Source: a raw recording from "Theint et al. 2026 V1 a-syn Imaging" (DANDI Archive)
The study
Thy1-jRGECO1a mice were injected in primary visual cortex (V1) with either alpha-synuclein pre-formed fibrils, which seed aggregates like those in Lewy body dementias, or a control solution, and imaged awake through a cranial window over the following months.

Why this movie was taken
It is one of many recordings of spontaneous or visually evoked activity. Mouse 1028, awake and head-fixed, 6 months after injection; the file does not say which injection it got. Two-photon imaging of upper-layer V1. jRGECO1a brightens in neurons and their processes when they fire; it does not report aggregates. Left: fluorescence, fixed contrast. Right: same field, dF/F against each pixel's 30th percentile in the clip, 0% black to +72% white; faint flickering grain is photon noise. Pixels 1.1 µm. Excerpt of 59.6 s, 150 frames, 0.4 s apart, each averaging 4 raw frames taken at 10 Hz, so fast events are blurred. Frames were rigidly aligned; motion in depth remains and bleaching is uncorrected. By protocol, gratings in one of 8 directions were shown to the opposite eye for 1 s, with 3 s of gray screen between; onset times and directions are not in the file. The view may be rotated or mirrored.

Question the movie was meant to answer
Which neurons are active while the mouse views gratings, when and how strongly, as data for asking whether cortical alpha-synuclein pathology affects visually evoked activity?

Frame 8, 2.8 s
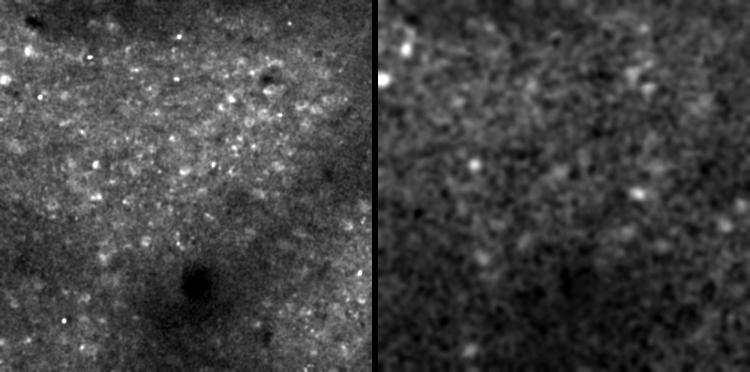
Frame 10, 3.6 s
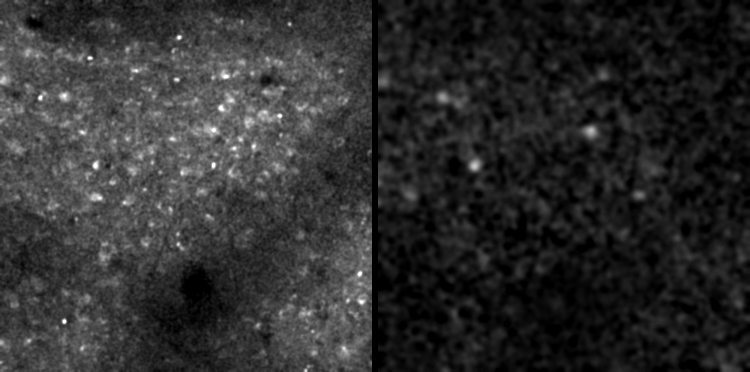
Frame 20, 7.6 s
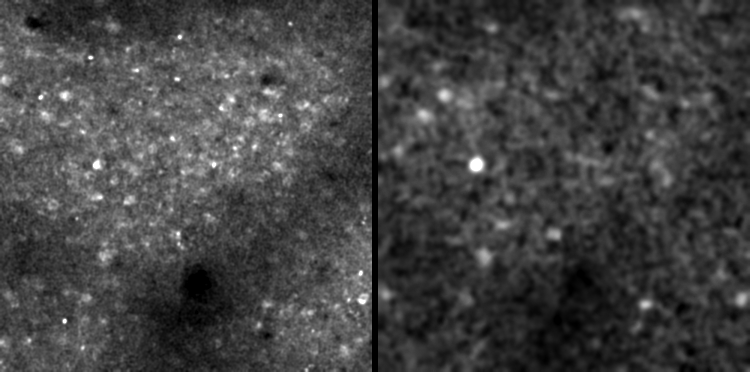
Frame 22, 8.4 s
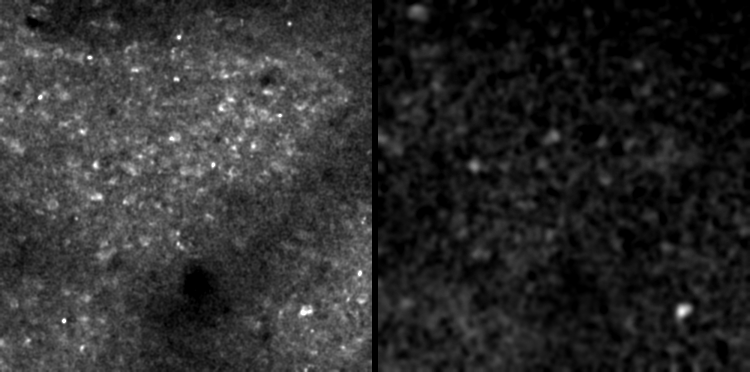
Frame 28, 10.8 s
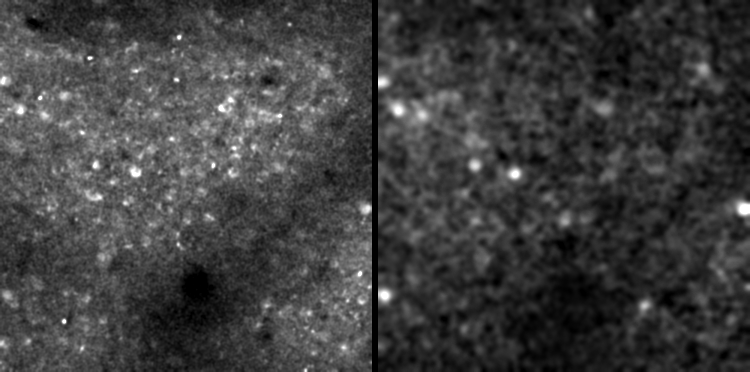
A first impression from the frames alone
One neuron that fires between population events rather than in them. In the frames shown, this site is raised mainly when the field is quiet. It is weak beside a narrow bright point at 1.6 s, strong at 8.4 s as a burst ends, faint at 22.0 and 23.6 s in near-silence, and moderate at 25.2 s before the broad recruitment. It fires alone at 33.6 s (earlier note) and is faint at 43.6 s. It is not evident at the peaks of 2.8–3.2, 10.8, 26.0, 34.8, 45.6 or 50.4 s, when its neighbours fire. Suppressed-by-contrast and stimulus-offset responses are known in the visual system, so this could be a cell that prefers gray screen or is released from inhibition. That is inference: onset times are missing, and a dim signal is easier to see in dark tissue.

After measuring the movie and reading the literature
A neuron that mostly misses its neighbours' bursts
One nerve cell in the visual cortex of an awake mouse mostly did not fire with the shared bursts around it, in one minute of gratings and again in one minute of black screen, so a preference for gray screen is unlikely to be the whole reason; loosely coupled cells like this are already known.

Tests that are missing or went against the idea come first. Grating onsets, running speed and cell type are not in the file, so the cause cannot be tested. In the grating movie the cell does not prefer quiet times: its 11 events fall at average population activity (percentile 0.48). Its correlation with the population is slightly positive without neuropil subtraction, in both movies. It shows no dip at population peaks.

What is seen is one real cell, a soma-sized body at (305, 311) that brightens by 0.52 at 8.4 s and 0.47 at 33.6 s, more than eleven times the noise, with no unusual motion. After neuropil correction it correlates at about -0.17 with the rest of the field, second lowest of 76 sites, whose median is 0.43. Depending on settings, about 3 to 10% of time-shifted traces are as low. Only 1 of 30 frames in the top fifth of population activity is raised, but with so few events 16 of 141 shifts do as well. One event at 45.6 s falls on a peak that the reader called empty.

The decisive check available is the black-screen movie of the same field, where this cell was picked in advance. Six of its 7 events lie in the lower 40% of population activity (5 of 141 shifts are as low), and r is -0.16 to -0.18 (about 1.4 to 4.3% of shifts). Against this, 1 of the 7 lies within a large event, and avoidance of the top fifth is not significant there (70 of 141 shifts). Inactive neighbouring points given the same subtraction correlate positively (median 0.35; 0 of 60 as low). Weak coupling in both conditions is therefore supported; inhibition by the bursts is not.

Because no gratings appear on the black screen, preference for gray is unlikely to be the whole reason. It may be a part: during gratings the cell is timed differently in the 4 s cycle from most sites, and removing that cycle leaves r = -0.07. Late gray and early onset responses cannot be told apart.

I read it as a weakly coupled 'soloist' (about 60%), a known class. PMC13171287 reports coupling preserved between spontaneous and driven activity in macaque V1, and PMC7224697 plots wide coupling in mouse visual cortex. Persistence across matched sites here is weak (Spearman 0.41 for 30 sites; 0.34, p = 0.067, without this cell), and a second site is also negative in both movies. Nothing is claimed beyond one cell, two one-minute excerpts and one mouse, and nothing about synuclein. The source paper could not be read. Full recordings at 10 Hz with onset times and running would decide.

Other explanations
1) Gray-preferring, suppressed-by-contrast or offset cell (reader's idea), about 20% as sole cause, and possibly a component. For: population rhythm of 3.98 s in gratings, absent in black screen; the cell has 4 s structure (fold p = 0.0002-0.001) at phase 1.3 s against 2.5-3.5 s for most sites, 5 of 11 events in one 0.4 s bin; little anti-correlation left after removing the cycle. Against: low coupling in black screen, where there is no 4 s structure (p = 0.84); event phases not significantly unimodal (p about 0.13). Onset times, which this test needs, are missing; the phase could equally be an early onset response.
2) Sparse cell independent of the population (about 20%; merges into the best explanation): event percentile at chance in gratings; top-fifth counts not significant in either movie. Against: 6 of 7 black-screen events in the lower 40%.
3) Neuropil over-subtraction making the sign negative: real possibility for the sign (r is slightly positive uncorrected in both movies); unlikely as the source of low coupling, since inactive local points have median r 0.40 and 0.35 under the same subtraction.
4) Opposite modulation by arousal or running, or a distinct cell class: cannot be tested (no behaviour or cell type).
5) Synuclein pathology: cannot be tested (injection unknown).
6) Visibility bias: dim signals show better in dark frames; explains the missed 45.6 s event and the 'quiet' impression, does not act on traces.
7) Several structures: the narrow point is separable; the two bright spots of the soma brighten together.

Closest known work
Nearest opened: PMC13171287 (passages), macaque V1 and V4: neurons form a continuum from choristers to soloists, and coupling is strongly correlated between spontaneous and stimulus-driven activity. Same: low coupling kept across visual conditions. Differs: macaque spikes, many cells, attention task.
PMC7224697 (opened, passages): awake mouse visual cortex, two-photon, 15,281 neurons from 64 experiments, gratings and movies; plots the distribution of population coupling. Differs: focus on stability of tuning.
PMC8643497 (opened, passages): fibril-seeded mice, S1 two-photon; pairwise correlations raised during whisking; no single anti-coupled cell in the passages read.
Okun et al. 2015, PMC4449271: could not be opened; known via the first two.
Left as new: only this one example in jRGECO1a mouse V1, with a possible off-phase timing to the grating cycle.

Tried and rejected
Motion or focus as source of the flashes (ordinary at event frames). Contamination by the narrow point (r = 0.14). Preference for quiet in gratings (none). Dips at peaks (none). Single-event dependence (no event drives r; it stays -0.14 to -0.20 and -0.12 to -0.28). Following the cell in rec_16235706 (different field). Rarity: r<0 with at least 5 events in 5 of 72, 2 of 87, 1 of 47, 1 of 51, 2 of 71 and 2 of 69 sites; 5% shift test passed by 3, 2, 0, 1, 1, 1 (8 of 397), so one movie's ranking proves nothing alone. Correction to my first report: that is 4 of the 5 other movies, including the one with this cell, not 3 of 5. One other matched site (130, 213) is also negative in both movies (-0.20, -0.33), so the cell is not unique.
Processing: 4-frame averaging (0.4 s) hides the order of events inside a bin; an adjacent-bin event may be a brief lead or lag (lags within 0.4 s give similar r, about -0.1 to -0.19). The 30th-percentile projection, smoothing and dark display affect what looks quiet but my traces came from the left panel. The 59.6 s excerpts (of 150 s and 300 s) could make a chance association with 7-11 events. Rigid alignment leaves depth motion, which could not favour one soma over adjacent controls at these amplitudes (inference).

